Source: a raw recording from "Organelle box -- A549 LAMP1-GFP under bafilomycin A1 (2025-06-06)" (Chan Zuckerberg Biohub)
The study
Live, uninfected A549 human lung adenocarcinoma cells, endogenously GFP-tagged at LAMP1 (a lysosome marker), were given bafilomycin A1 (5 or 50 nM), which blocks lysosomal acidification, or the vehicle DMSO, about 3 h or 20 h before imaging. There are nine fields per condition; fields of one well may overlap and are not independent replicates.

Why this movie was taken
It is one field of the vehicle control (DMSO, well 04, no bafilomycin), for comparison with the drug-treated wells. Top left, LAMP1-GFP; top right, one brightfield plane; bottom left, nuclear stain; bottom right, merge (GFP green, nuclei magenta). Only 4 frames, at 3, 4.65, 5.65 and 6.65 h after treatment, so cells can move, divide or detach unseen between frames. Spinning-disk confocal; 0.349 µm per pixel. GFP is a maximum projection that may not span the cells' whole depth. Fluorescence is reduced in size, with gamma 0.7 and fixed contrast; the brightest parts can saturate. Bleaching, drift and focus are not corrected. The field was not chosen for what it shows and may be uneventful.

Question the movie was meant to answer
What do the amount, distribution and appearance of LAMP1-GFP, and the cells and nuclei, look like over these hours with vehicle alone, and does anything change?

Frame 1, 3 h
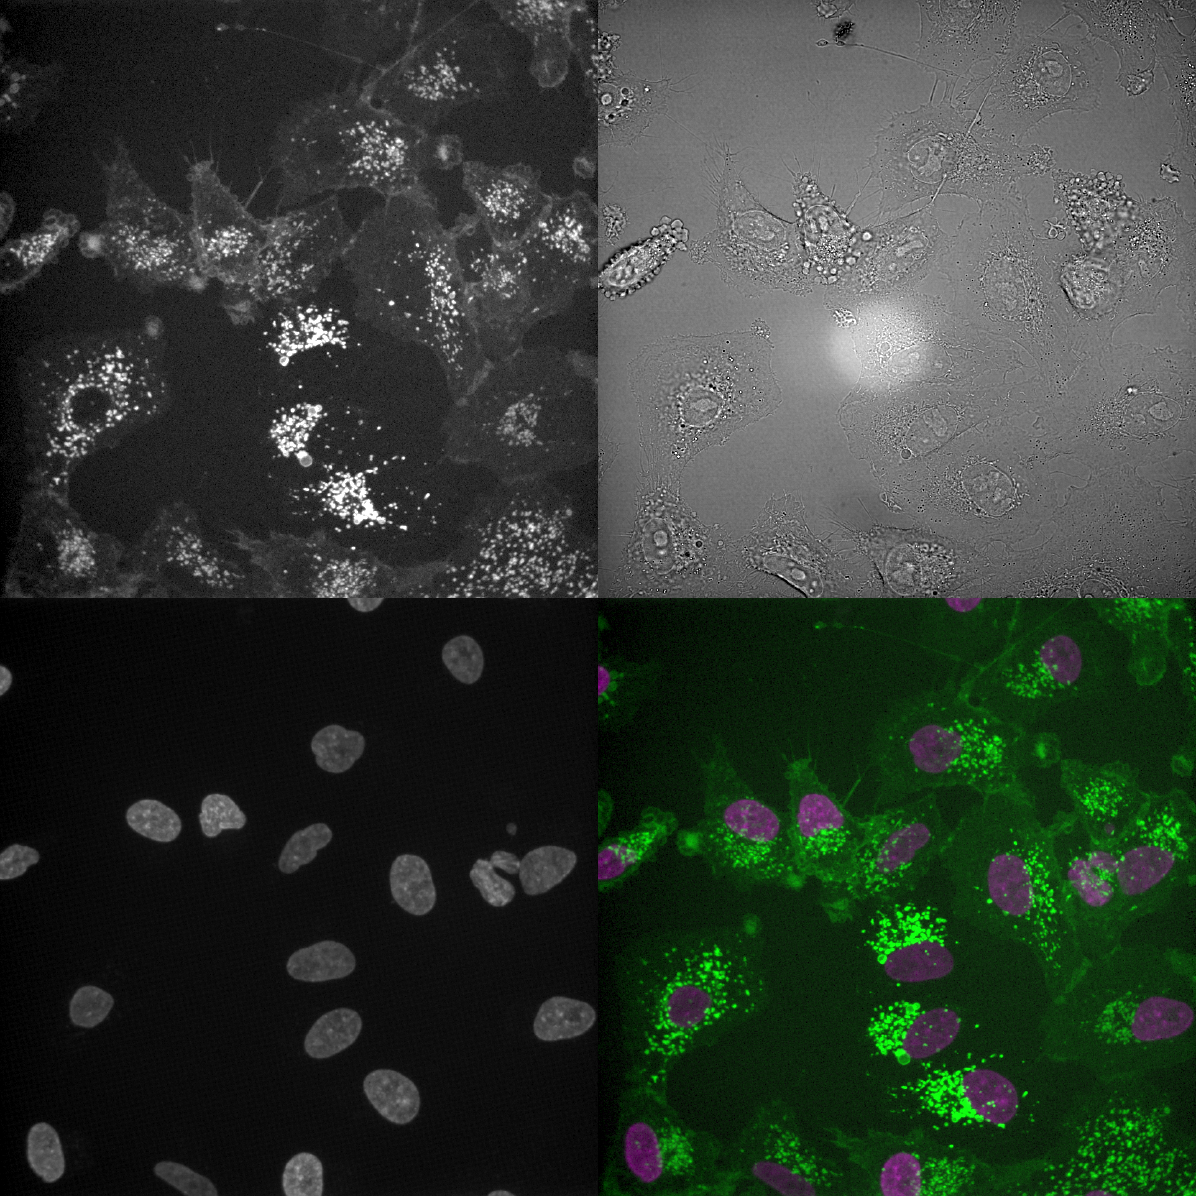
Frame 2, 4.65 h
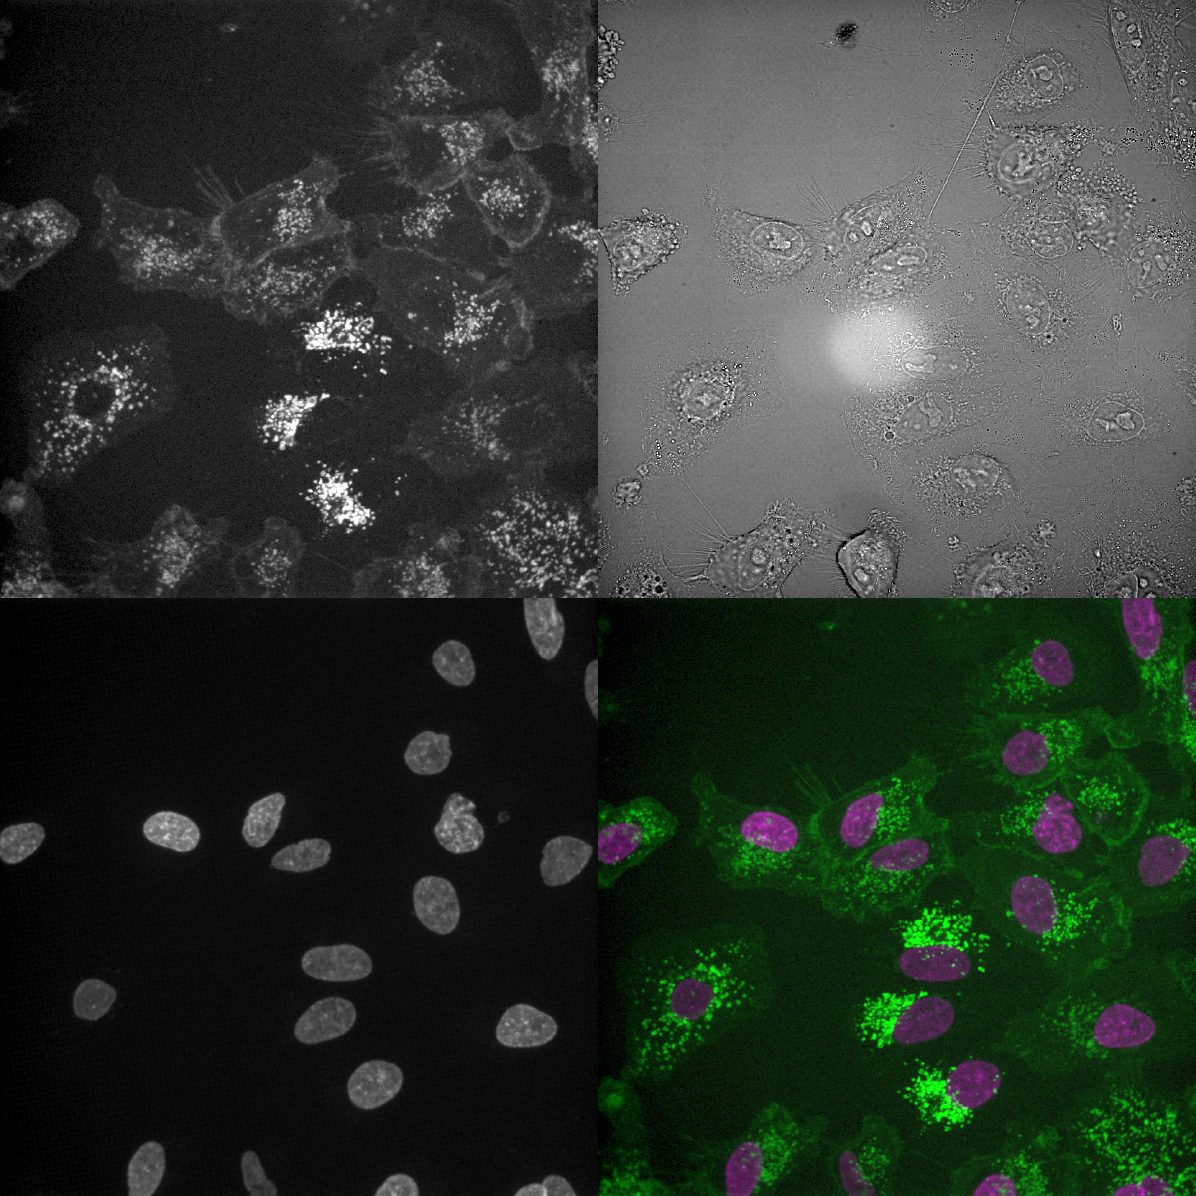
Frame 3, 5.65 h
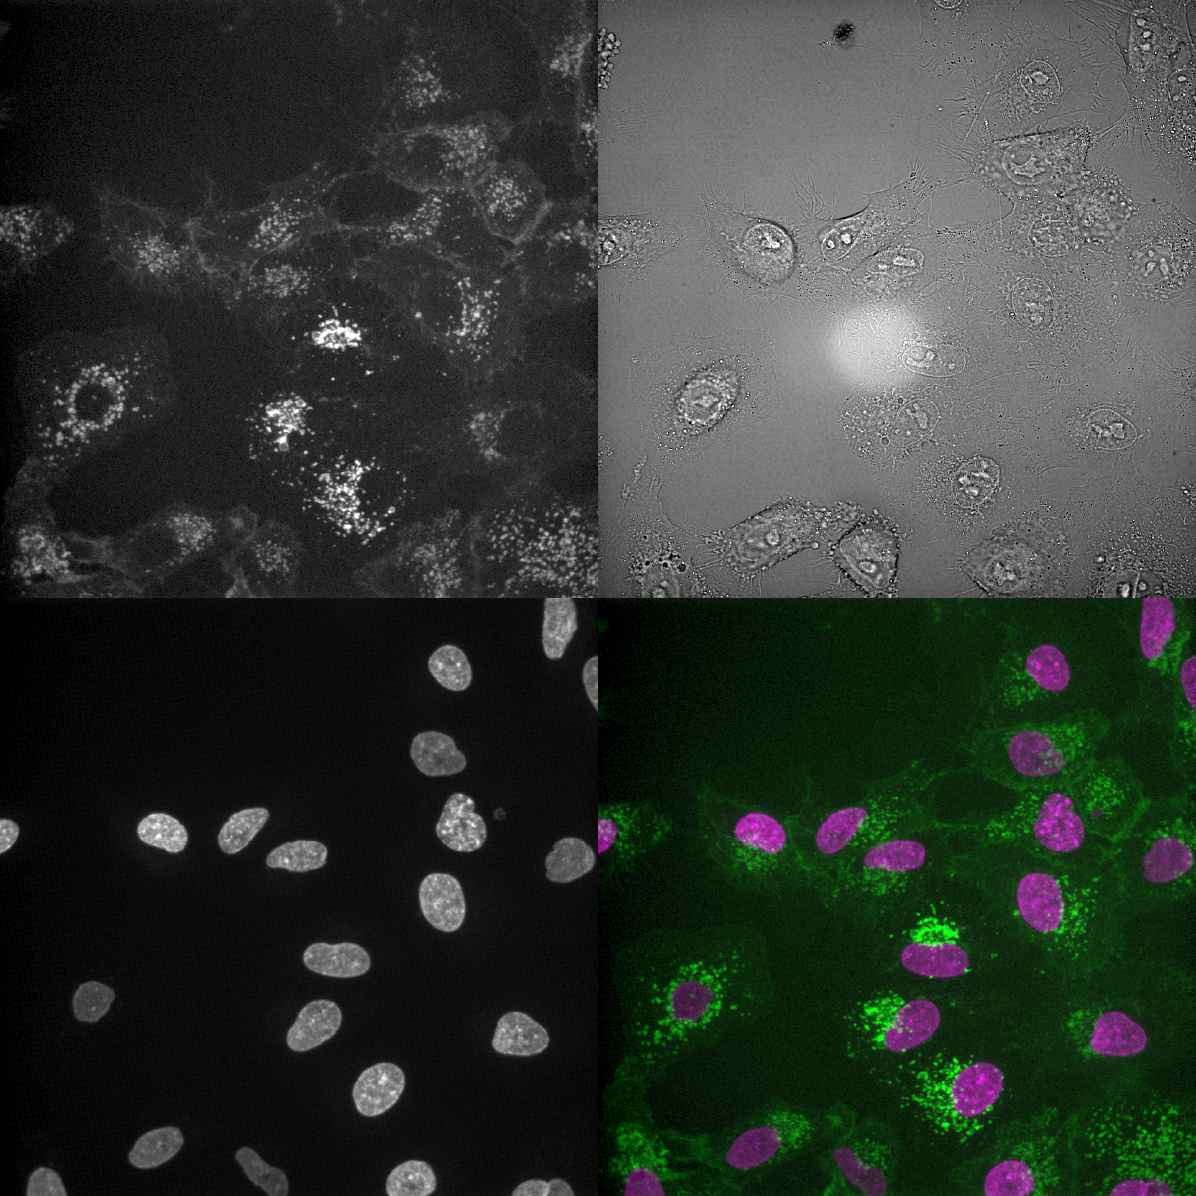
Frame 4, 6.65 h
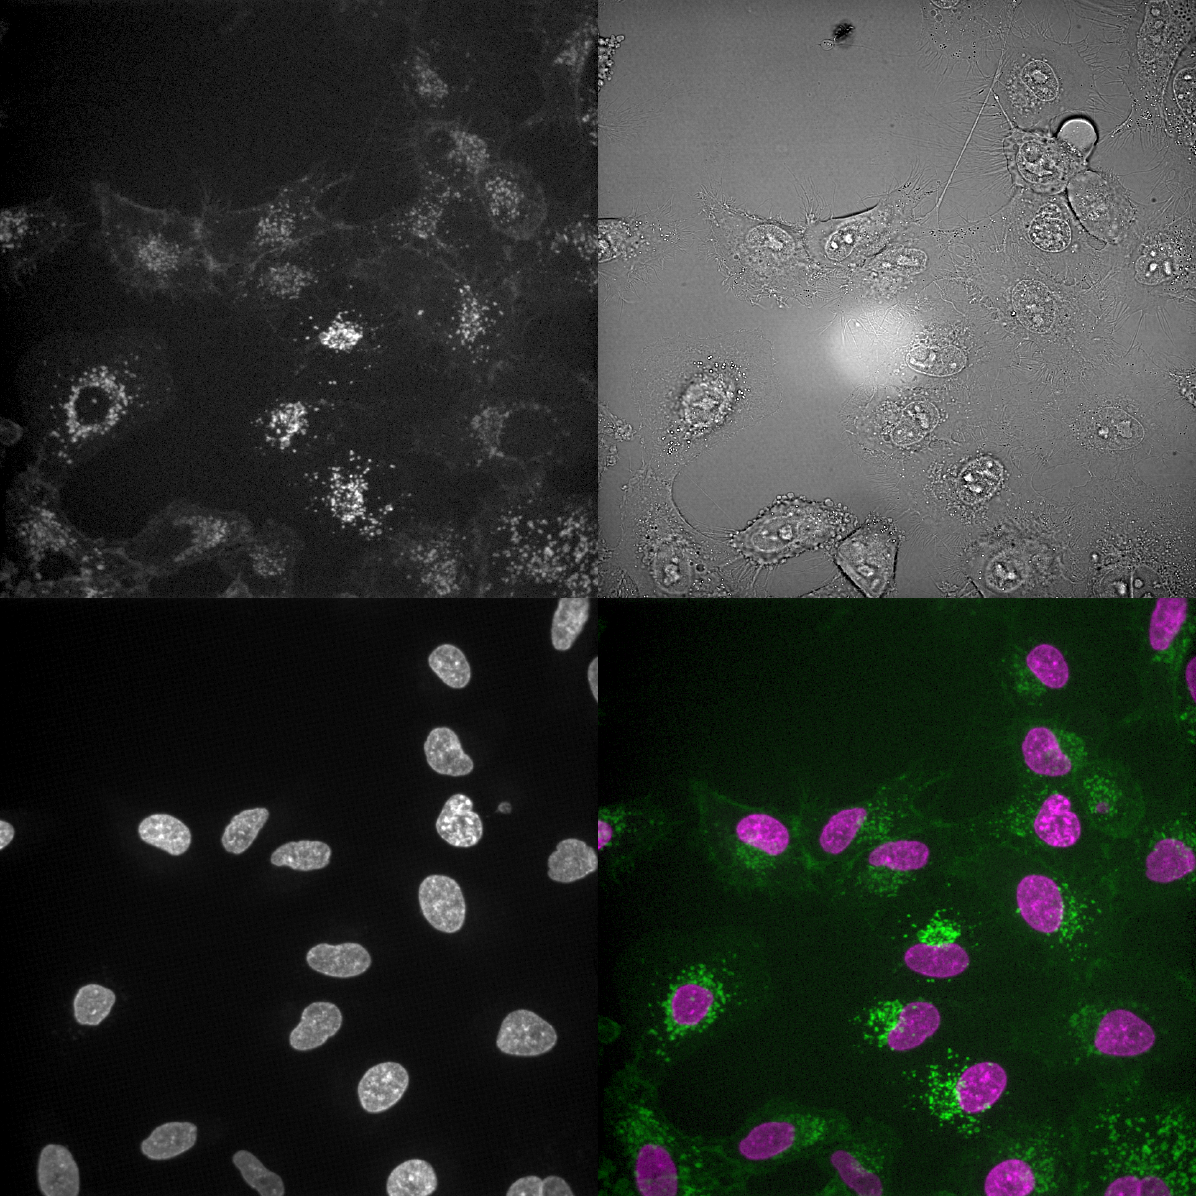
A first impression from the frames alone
A cell with only a small DNA body and no visible full-sized nucleus keeps LAMP1 puncta and its cell body for at least 3.65 h. Seen: the DNA body is far smaller than any nucleus and persists in all four frames. Its cell keeps LAMP1 puncta, goes from blebbed to a sharply bordered rounded outline, and does not visibly fragment. The body stays close to the lobed nucleus while both cells move; a faint DNA-stained strand runs between them at 4.65 h and a short fragment lies in the gap at 6.65 h. Known: chromatin bridges can tether daughters after faulty segregation. Inference: this may be a near-anucleate daughter of a grossly unequal division, in effect a natural cytoplast whose lysosomes persist for hours without a full genome. A large anucleate fragment or a slow death remnant are the alternatives.

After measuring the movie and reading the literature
A nearly nucleus-free cell keeps its lysosomes for hours
In one of six movies of lung cancer cells, a single drug-free cell with only a speck of DNA and no visible nucleus still had clustered lysosomes and an attached body across 3.65 hours; a faulty division is the likeliest origin but was not filmed.

Untested first: no frame shows the division, and the panels cannot test depth, viability or lysosomal acidity. What is seen is one cell, in one of six movies, in all four frames.

A cell without a nucleus cannot renew its messages, yet laboratory cytoplasts stay adherent for hours. Here a well-outlined LAMP1 cell carries one DNA-stained body of 16 to 30 µm², worth 1.3 to 4.1% of a median nucleus. No second nucleus is visible when contrast is stretched. Diffuse DNA-channel excess is 1 to 4% of a nucleus against cytoplasm, or 2 to 5% against the field median. A defocused object elsewhere gave 115,000 units against 34,000 to 62,000 here, a margin of only 1.8 to 3.4-fold. The better evidence is that lysosomes occupy the centre: 12 to 16 puncta within 5.2 µm, against 0 to 11 over neighbouring nuclei.

The cell retains 50, 42, 49 and 44 puncta of neighbour-like contrast. Neighbours' medians were higher (90, 79, 76, 58), though counted over different areas, so a normal complement is not claimed. GFP fell 37% here and 41% field-wide. Blebs present to 5.65 h are gone at 6.65 h.

Its neighbour has two chromatin lobes at 3 h and one lobed nucleus from 4.65 h, with 1.24 to 1.65 times the median DNA signal. Dye uptake varies too much to prove a doubled genome. A DNA-positive path exceeds 299 of 300 background paths in frames 2 and 4, but not in frames 1 and 3. I infer a division leaving nearly all chromatin in one daughter (about 0.6). Cytofission (0.2), slow death (0.1) and a hidden nucleus (0.07) remain open.

Could processing have made it? Maximum projection can place lysosomes from above or below a nucleus over it, and can superimpose the DNA body on another cell; it cannot remove an in-focus nucleus. The nuclear panel's depth is unstated, so limited depth could hide one. Gamma and fixed contrast were inverted for sums, not calibrated; size reduction may break or blur the strand. Gaps between frames hide origin and continuity.

None of five other movies shows another; the search would miss wholly DNA-free cells. The event is in vehicle, so nothing links it to bafilomycin.

The record is silent. The nearest opened paper shows collapsed anaphase and abnormal nuclei after SRBD1 loss. What is left as new is one spontaneous case with LAMP1 puncta followed for 3.65 h. Filming from before mitosis with histone, lamin and acidity markers would decide its origin and health.

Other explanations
1. Cytofission: an interphase cell with a lobed nucleus pulled off cytoplasm carrying a nuclear bud, about 0.2. For: strand, lobes and lower punctum count fit equally. Against: rounded partner with two separate-looking chromatin lobes in frame 1 suggests mitosis, by eye only. Not testable without earlier frames.
2. Slow death with a shrunken or lost nucleus, about 0.1. For: blebbed in frames 1 to 3, fewer puncta, rounded sharp border in frame 4. Against: body dim rather than pyknotic and enlarging; blebs gone by frame 4; blebbed cells with ordinary nuclei occur. No death marker.
3. Full nucleus outside the imaged depth, about 0.07. For: depth of the nuclear panel unknown; DNA-channel margin over the control only 1.8 to 3.4-fold; faint haze by the body in frame 4. Against: puncta fill the centre; no brightfield outline.
4. DNA body above or below the cell, or debris, about 0.03. For: GFP is a maximum projection. Against: inside the LAMP1 outline in 4 of 4 frames. The cell would still lack a visible nucleus.

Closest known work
Nearest opened: PMC11830093 (passages): in SRBD1-degron human cells chromatids are briefly pulled apart, collapse together and decondense into abnormal nuclei; bridges also occur. Same: failed segregation giving one abnormal nucleus, and bridges. Differs: induced; passages read describe no chromatin-poor sister or lysosomes.
PMC7500557 (part opened): REF52 and HT1080 cytoplasts made by cytochalasin and centrifugation are spread 3 to 5 h after reseeding. Same: nucleus-free cell bodies stay adherent for hours. Differs: artificial; mechanics; no match for 'lysosom'.
PMC12341899 (passages): enucleated Amoeba migrate; cites migrating enucleated fibroblasts and amoebae viable 12 days after enucleation. Differs: organism and method.
PMC3672163, PMC5797227 (passages): induced monopolar cytokinesis, a furrow without a bipolar spindle; fate of a DNA-free product not described in the passages read.
PMC8699595, PMC12940321 (not opened; abstracts): chromatin bridges in cytokinesis. PMC2645504 (not opened; abstract): cytofission modelling.
Left as new: only that one spontaneous case in A549 retains LAMP1 puncta for 3.65 h.

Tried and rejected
Hidden nucleus: disfavoured by DNA excess and lysosome position, but the first comparison used unlike backgrounds; corrected margin 1.8 to 3.4-fold. LAMP1 fall as a cell-specific decline: rejected, field-wide. 'Normal lysosome number': dropped, below the neighbours' median in 4 of 4 frames with unequal counting areas. DNA signal as proof of a doubled genome: rejected. Frame 4 rise of the body (about 3-fold against 1.8-fold for the median nucleus since frame 1): unexplained; dye, focus or real, not interpreted. Continuous tether: not supported in frames 1 and 3. Repeat: 0 of 5. Projection and processing: see report. Searches on anucleate daughters, mispositioned spindles, nondisjunction, spontaneous enucleation and cytofission gave no direct match; word searches in PMC1762334 and PMC10858565 gave nothing useful.

